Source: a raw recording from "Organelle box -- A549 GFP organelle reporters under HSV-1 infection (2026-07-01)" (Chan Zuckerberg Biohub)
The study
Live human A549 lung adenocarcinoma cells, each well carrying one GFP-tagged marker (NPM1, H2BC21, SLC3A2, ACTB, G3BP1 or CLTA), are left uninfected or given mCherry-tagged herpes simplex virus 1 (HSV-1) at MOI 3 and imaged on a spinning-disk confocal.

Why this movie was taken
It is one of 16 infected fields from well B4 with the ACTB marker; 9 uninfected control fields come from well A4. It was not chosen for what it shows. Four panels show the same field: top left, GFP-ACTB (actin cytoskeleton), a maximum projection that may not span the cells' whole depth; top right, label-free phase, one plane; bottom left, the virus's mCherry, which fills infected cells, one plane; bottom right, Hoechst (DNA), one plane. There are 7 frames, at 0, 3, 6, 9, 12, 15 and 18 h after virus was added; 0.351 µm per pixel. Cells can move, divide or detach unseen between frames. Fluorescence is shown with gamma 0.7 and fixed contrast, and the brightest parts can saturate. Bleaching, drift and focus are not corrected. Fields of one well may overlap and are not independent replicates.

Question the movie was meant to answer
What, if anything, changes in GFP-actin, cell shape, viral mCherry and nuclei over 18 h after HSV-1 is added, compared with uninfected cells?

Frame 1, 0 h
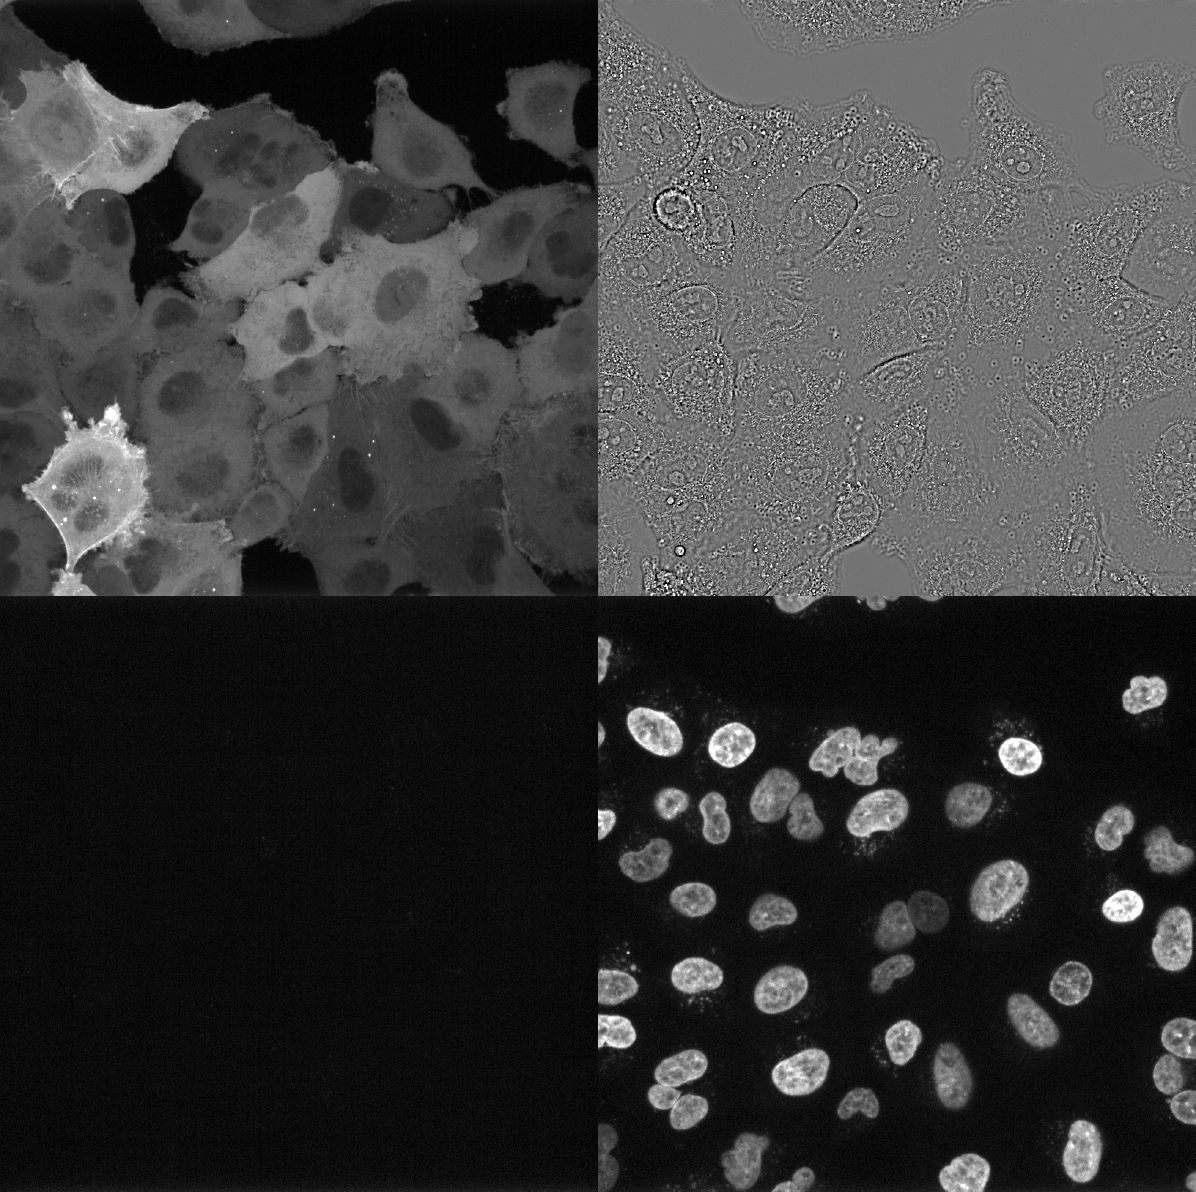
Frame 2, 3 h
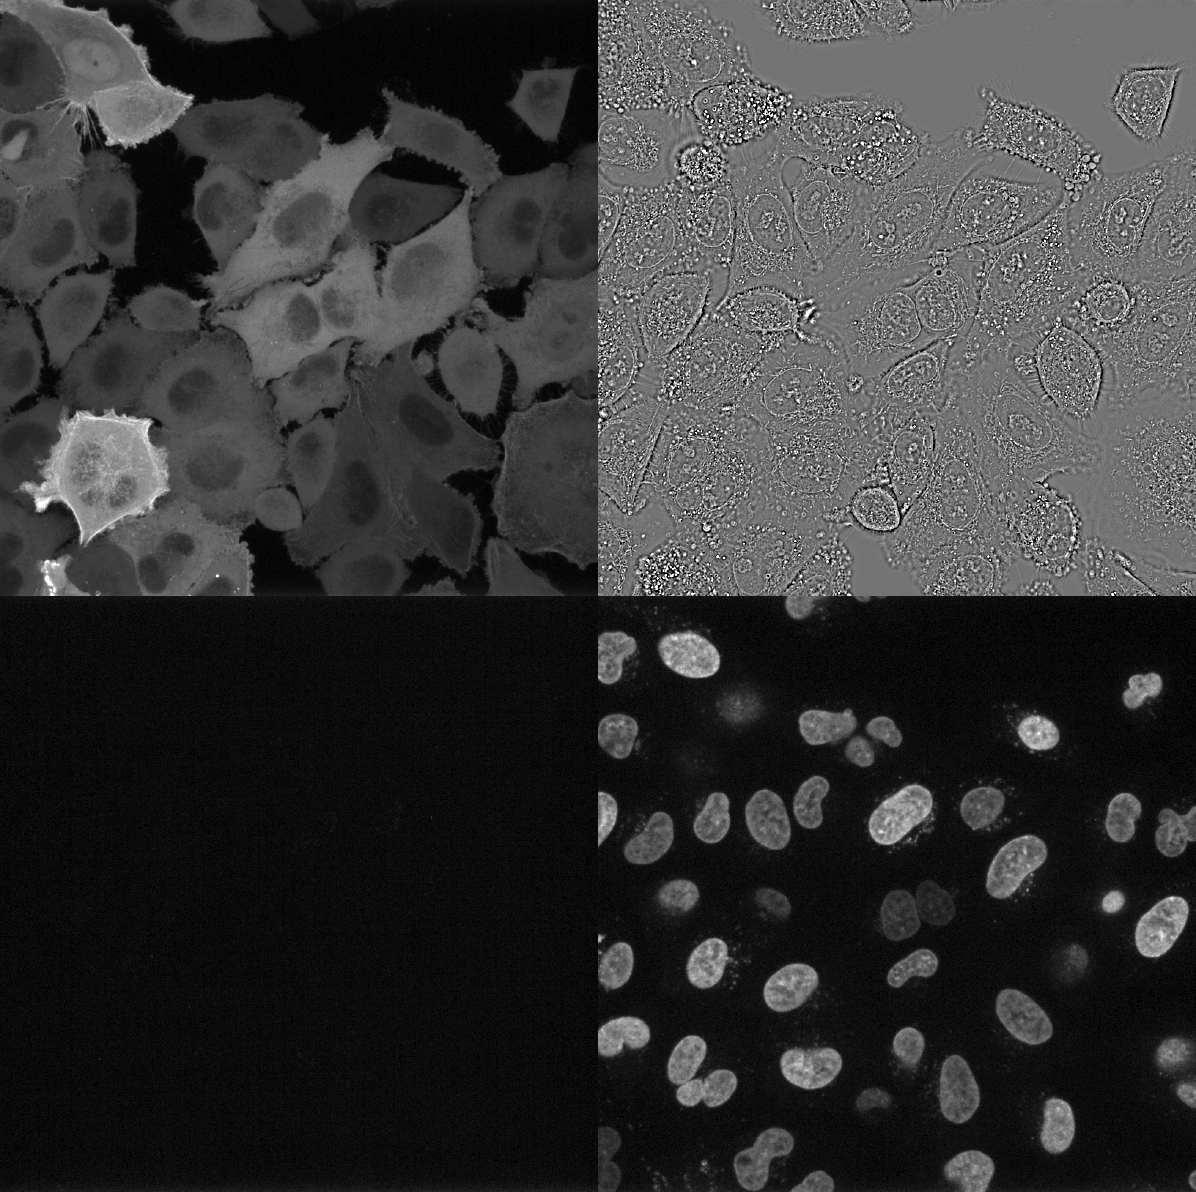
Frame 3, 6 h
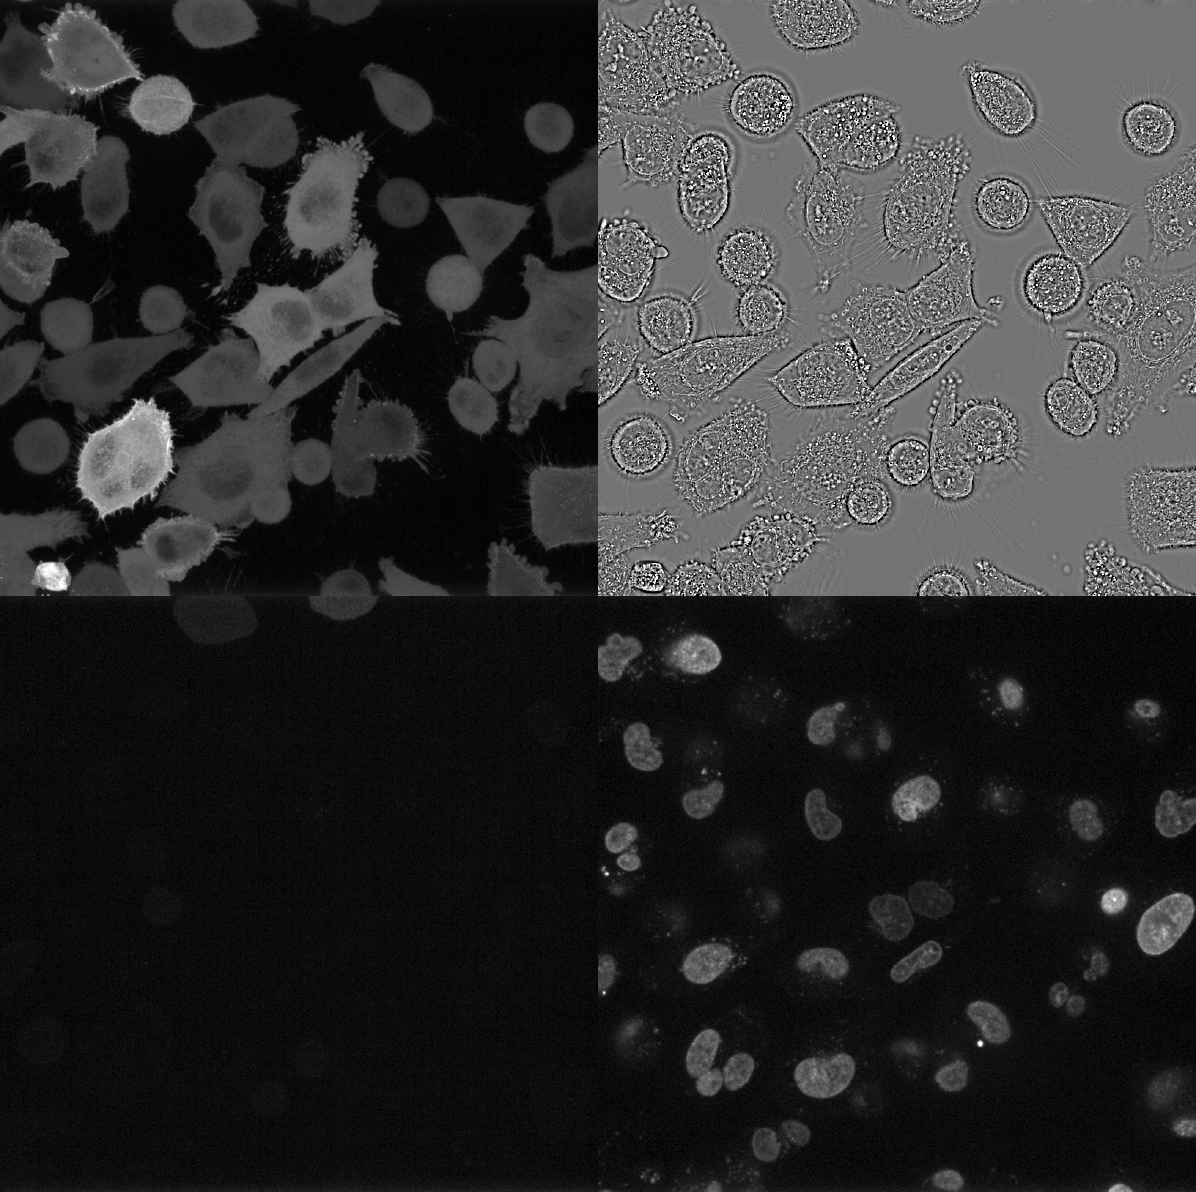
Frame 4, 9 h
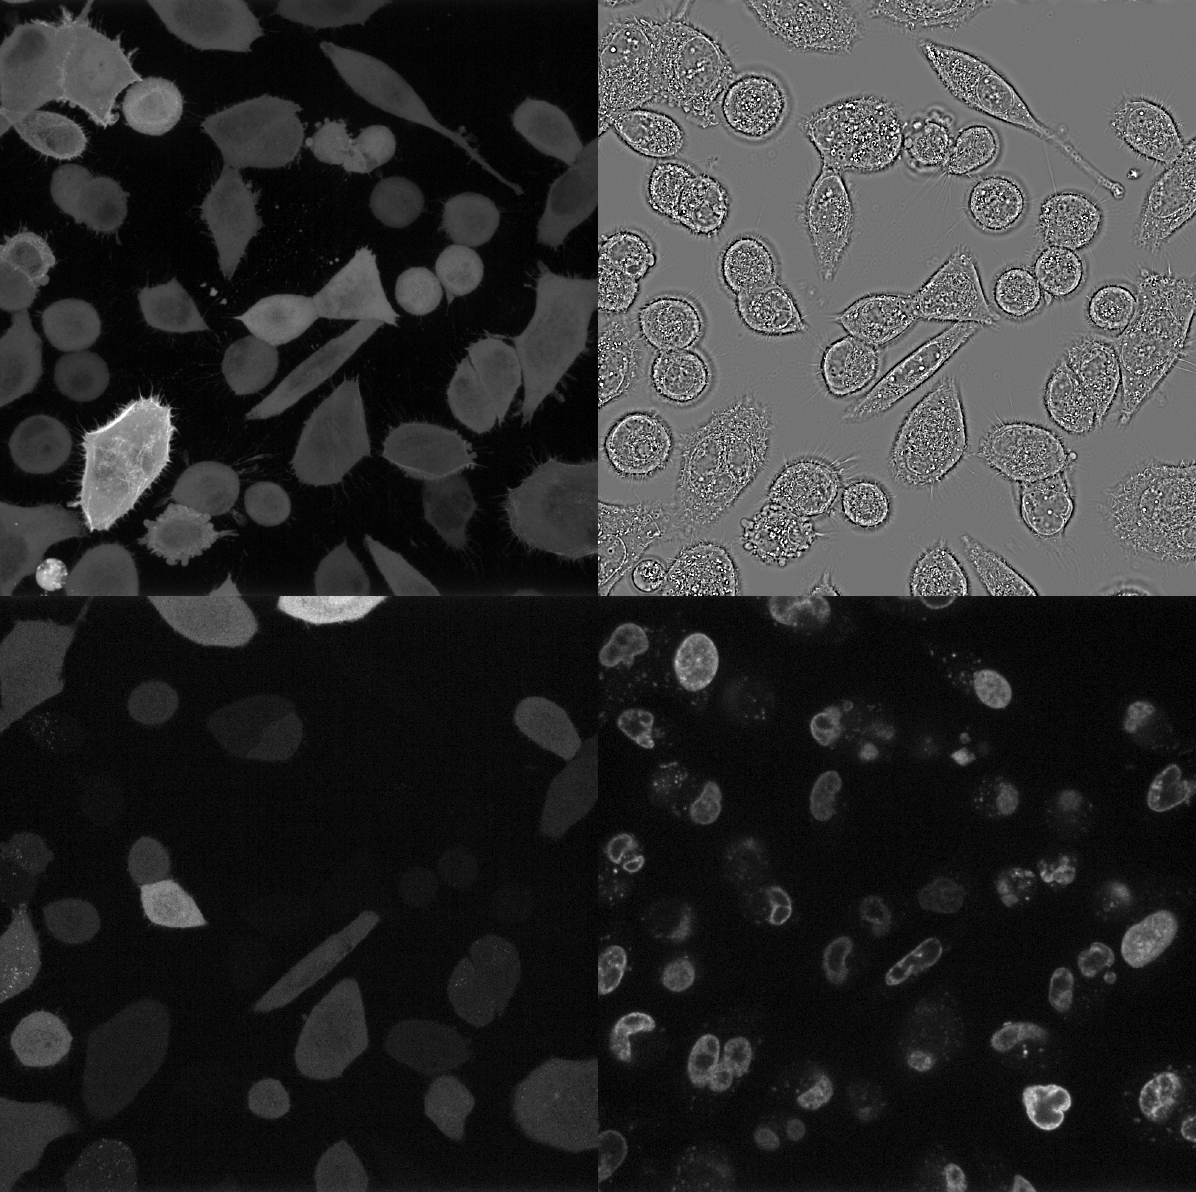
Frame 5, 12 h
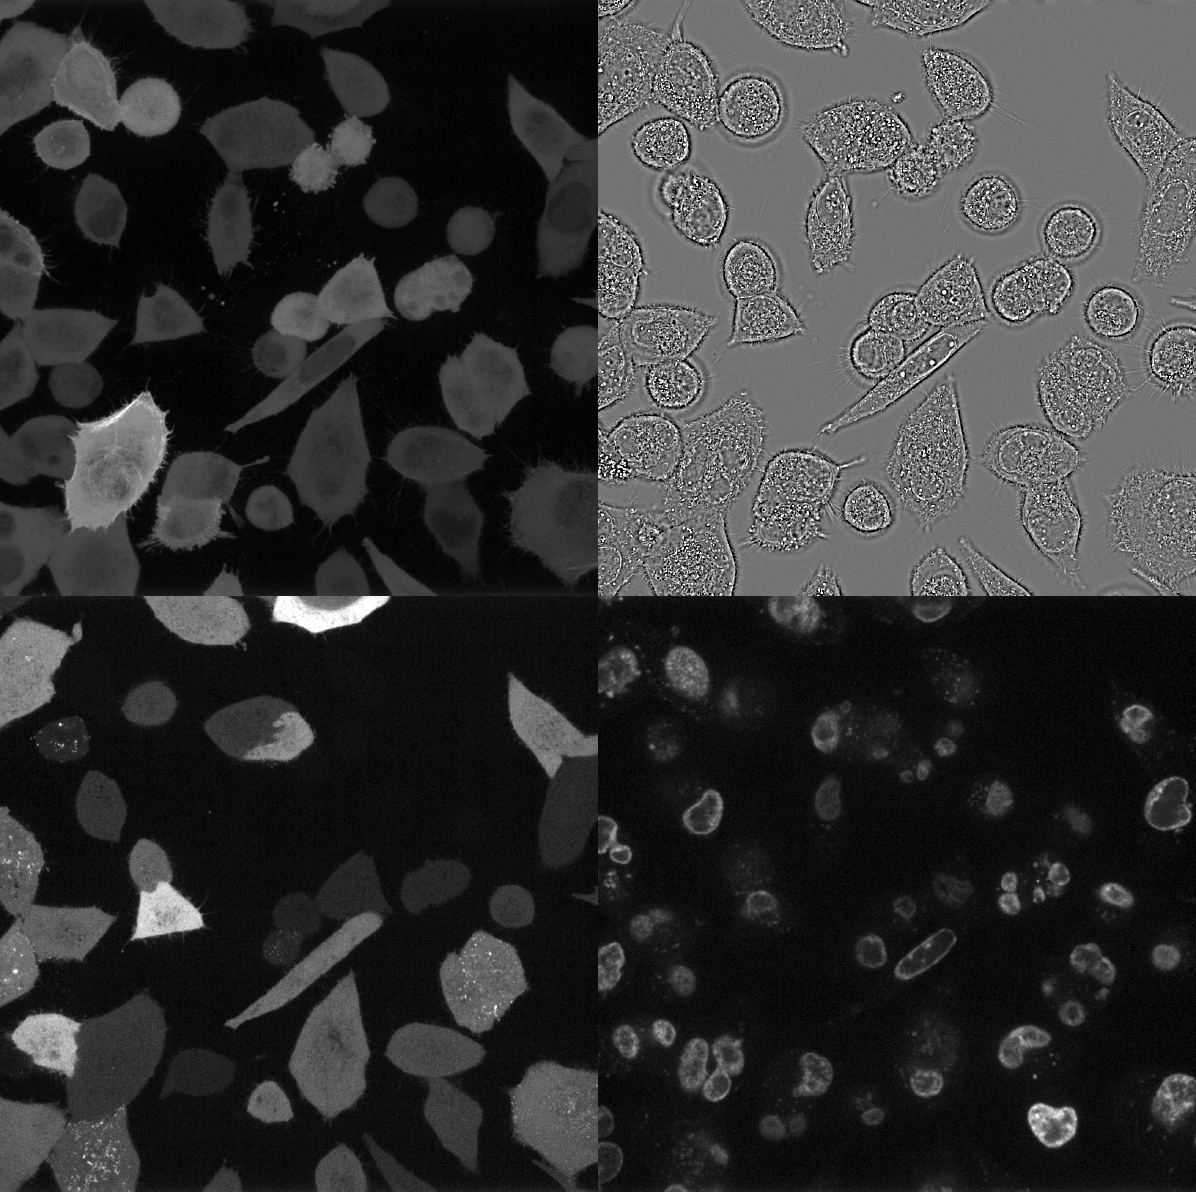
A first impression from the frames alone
The sheet retracts and rounds up before viral reporter is detectable. Frames: gaps and spiky retracting margins appear by 3 h with mCherry at background. By 6 h cover falls from about 80 to 52% while mCherry is only just visible in a few cells. Uninfected fields gain cover over the same hours. Established: entry signalling and tegument proteins such as vhs act before new late viral proteins accumulate. Inference: adhesion or contractility is changed by entry, by early viral functions or by another inoculum component. Much of the later shape change is set in this window.

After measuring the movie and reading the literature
Cell layer shrinks while virus marker is faint
In 3 of 3 fields of lung cells given herpes simplex virus, the cell layer lost cover by 6 hours while 54 of 64 measured cells were still below the detection level for the virus's red marker; what caused the shrinkage, and whether each shrinking cell moved before its own marker came on, was not tested.

First, what could not be tested. The movies hold no mock inoculum, no early-gene reporter, one well per condition and one frame every 3 h. They cannot say whether entry, early viral genes or the inoculum starts the retraction, nor show that each cell retracts before its own reporter appears.

What is seen is a field-level order. All 3 infected fields lose cover by 6 h (.818 to .528, .947 to .842, .762 to .562), while all 3 uninfected fields gain it. At 6 h, 54 of 64 segmented infected cells are below the mCherry threshold. By 9 h the reporter is strong, and at 18 h 46 of 49 segmented cells are positive. Of 46 linked negative cells, 33 turn positive by 9 h and 13 do not.

Several results narrow the first reader's account. At 3 h there is no clear net cover loss, and one field still gains; spreading has stopped, gaps open locally in the main field, and phase rims rise 1.8- to 2.9-fold against 0.7- to 1.4-fold in controls, where focus may contribute. Ragged margins at 3 h are not general: perimeter per area falls in B4_5. That field retracts mostly at 6-9 h, and its phase texture hardly changes by 6 h. Only 32% of its eventual cover loss is reached by 6 h, against 85 and 57% in the others. At high gain several round cells already show faint mCherry at 6 h, including 4 of 8 compact cells. The per-cell threshold is imperfect, with a few control objects above it.

Could the imaging make this? GFP is a maximum projection and dims, but four thresholds agree and phase outlines match by eye. mCherry is a single plane with gamma, so part of the lag may be detection.

The simplest explanation is known HSV-1 rounding with a lagging reporter, about 70%, inferred. In fibroblasts at the same MOI, ICP0 is visible from 2-3 h, stress fibres change next, and rounding starts as a late glycoprotein appears (PMC7948757). Rounding tied to late protein (PMC10317221) and HeLa effects from 8-10 h (PMC6249643) count against a purely early-gene cause. What is left as new is the timing in these A549 cells, from one well. Mock and UV-inactivated inoculum, with an ICP0 or ICP4 reporter imaged every 10 min, would decide the cause.

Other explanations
Inoculum component, medium exchange or well effect, about 12%. For: no mock-treated well, one well per condition, infected fields start denser (.76-.95 against .69-.71 cover). Against: retraction progresses to 9 h without recovery, and nearly all cells become reporter-positive.
Entry signalling or tegument such as vhs, before viral gene expression, about 10%. For: spreading stops and phase rims rise by 3 h with mCherry at background. Against: most retraction is at 3-9 h, when viral genes should be on (inference); PMC10317221 ties rounding to late protein.
Imaging or processing artefact, about 3% for cover, higher for the 3 h phase-rim rise (focus) and for the apparent lag. GFP is a maximum projection that may miss thin margins, and GFP in cells dims (81.7 to 67.9 in B4_6 at 0-6 h; controls change little), which could lower thresholded cover. Four thresholds agree, and outlines in single-plane phase match by eye. Phase texture agrees clearly in 2 of 3 fields by 6 h, and in B4_5 by 9 h.
The reporter lag itself may be partly instrumental: mCherry is one plane with gamma and a fixed black point, so weak signal in thin or out-of-plane cells can be missed.
Mitosis or crowding, under 2%: controls with mitoses fill the field.

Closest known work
Nearest: PMC7948757 (opened), dual-reporter HSV-1 at MOI 3 in human fibroblasts; eYFP-ICP0 from 2-3 hpi, stress-fibre changes initiated in stage 2, rounding from stage 3 as late gC-mCherry appears. Same: staged, heterogeneous rounding within hours. Differs: fibroblasts, other reporters, no field cover. Left as new here: only the A549 timing and cover numbers from one well.
PMC5215335 (opened): cells infected with virus lacking pUL7/pUL51 round and detach faster than with wild type; the complex sits at focal adhesions. Same: HSV-1 rounding and adhesion. Differs: fixed, 8 and 16 h.
PMC10317221 (opened): fibroblast rounding depends on late protein output; virus without VP22 spreads without it. Differs: imaged later.
PMC6249643 (opened): label-free HSV-1-GFP in HeLa at MOI 10; cytopathic effect from 8-10 hpi. Same: live label-free timing. Differs: cell line; no sample between 0 and 8 h.
PMC8500954 (opened): HSV-1 raises active RhoA and stress fibres in trabecular cells at 12 h. Differs: later, other cell.
PMC2882321 (opened; words searched gave nothing useful; abstract): ICP0 dismantles microtubules. Differs: no cell-cover result read.
PMC5425256 (opened, a check, no match to the words searched; abstract): vaccinia F11 drives ROCK-mediated contraction from 2 h. A different virus.
PMC10385634 (abstract only): ICP4-linked Rap1b activation early in HSV-1 infection; not tested here.

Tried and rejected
Net retraction by 3 h: rejected (changes -.013, +.022, -.004); replaced by stopped spreading and a phase-rim rise.
Each cell rounds before its own reporter: not established. Faint mCherry is visible in several round cells at 6 h, 4 of 8 compact cells are already positive, and positives are 16 or 33% of cells depending on threshold.
First watershed missed isolated round cells and was replaced, which still splits and merges cells. A check stopped with an error before its uninfected test; a check supplied a different one around nuclei: 1 of 278 control patches above +1.5, and 4 of the 156 valid infected patches at 0-3 h. That control rate is flattering, because the flat field was built from the same control frames and the patches are not whole round cells. In a check control objects exceeded the threshold in 1 of 4 (A4_5, 6 h), 1 of 9 (A4_5, 9 h) and 2 of 2 (A4_1, 9 h, almost no gap left for background), so the per-cell threshold is not clean.
Nuclear rim/centre ratio as an earlier infection marker: noisy (6 h above 1.1: infected .16, .43, .25; controls .05, .17, .25; controls at other times up to .31), so it does not date infection before the reporter. In-plane nuclear area fell 0-3 h in 3 of 3 infected fields but also in control A4_5, so it was not used.
Folders other4 and other9 were already on disk but never opened through the tool, so they were not used.

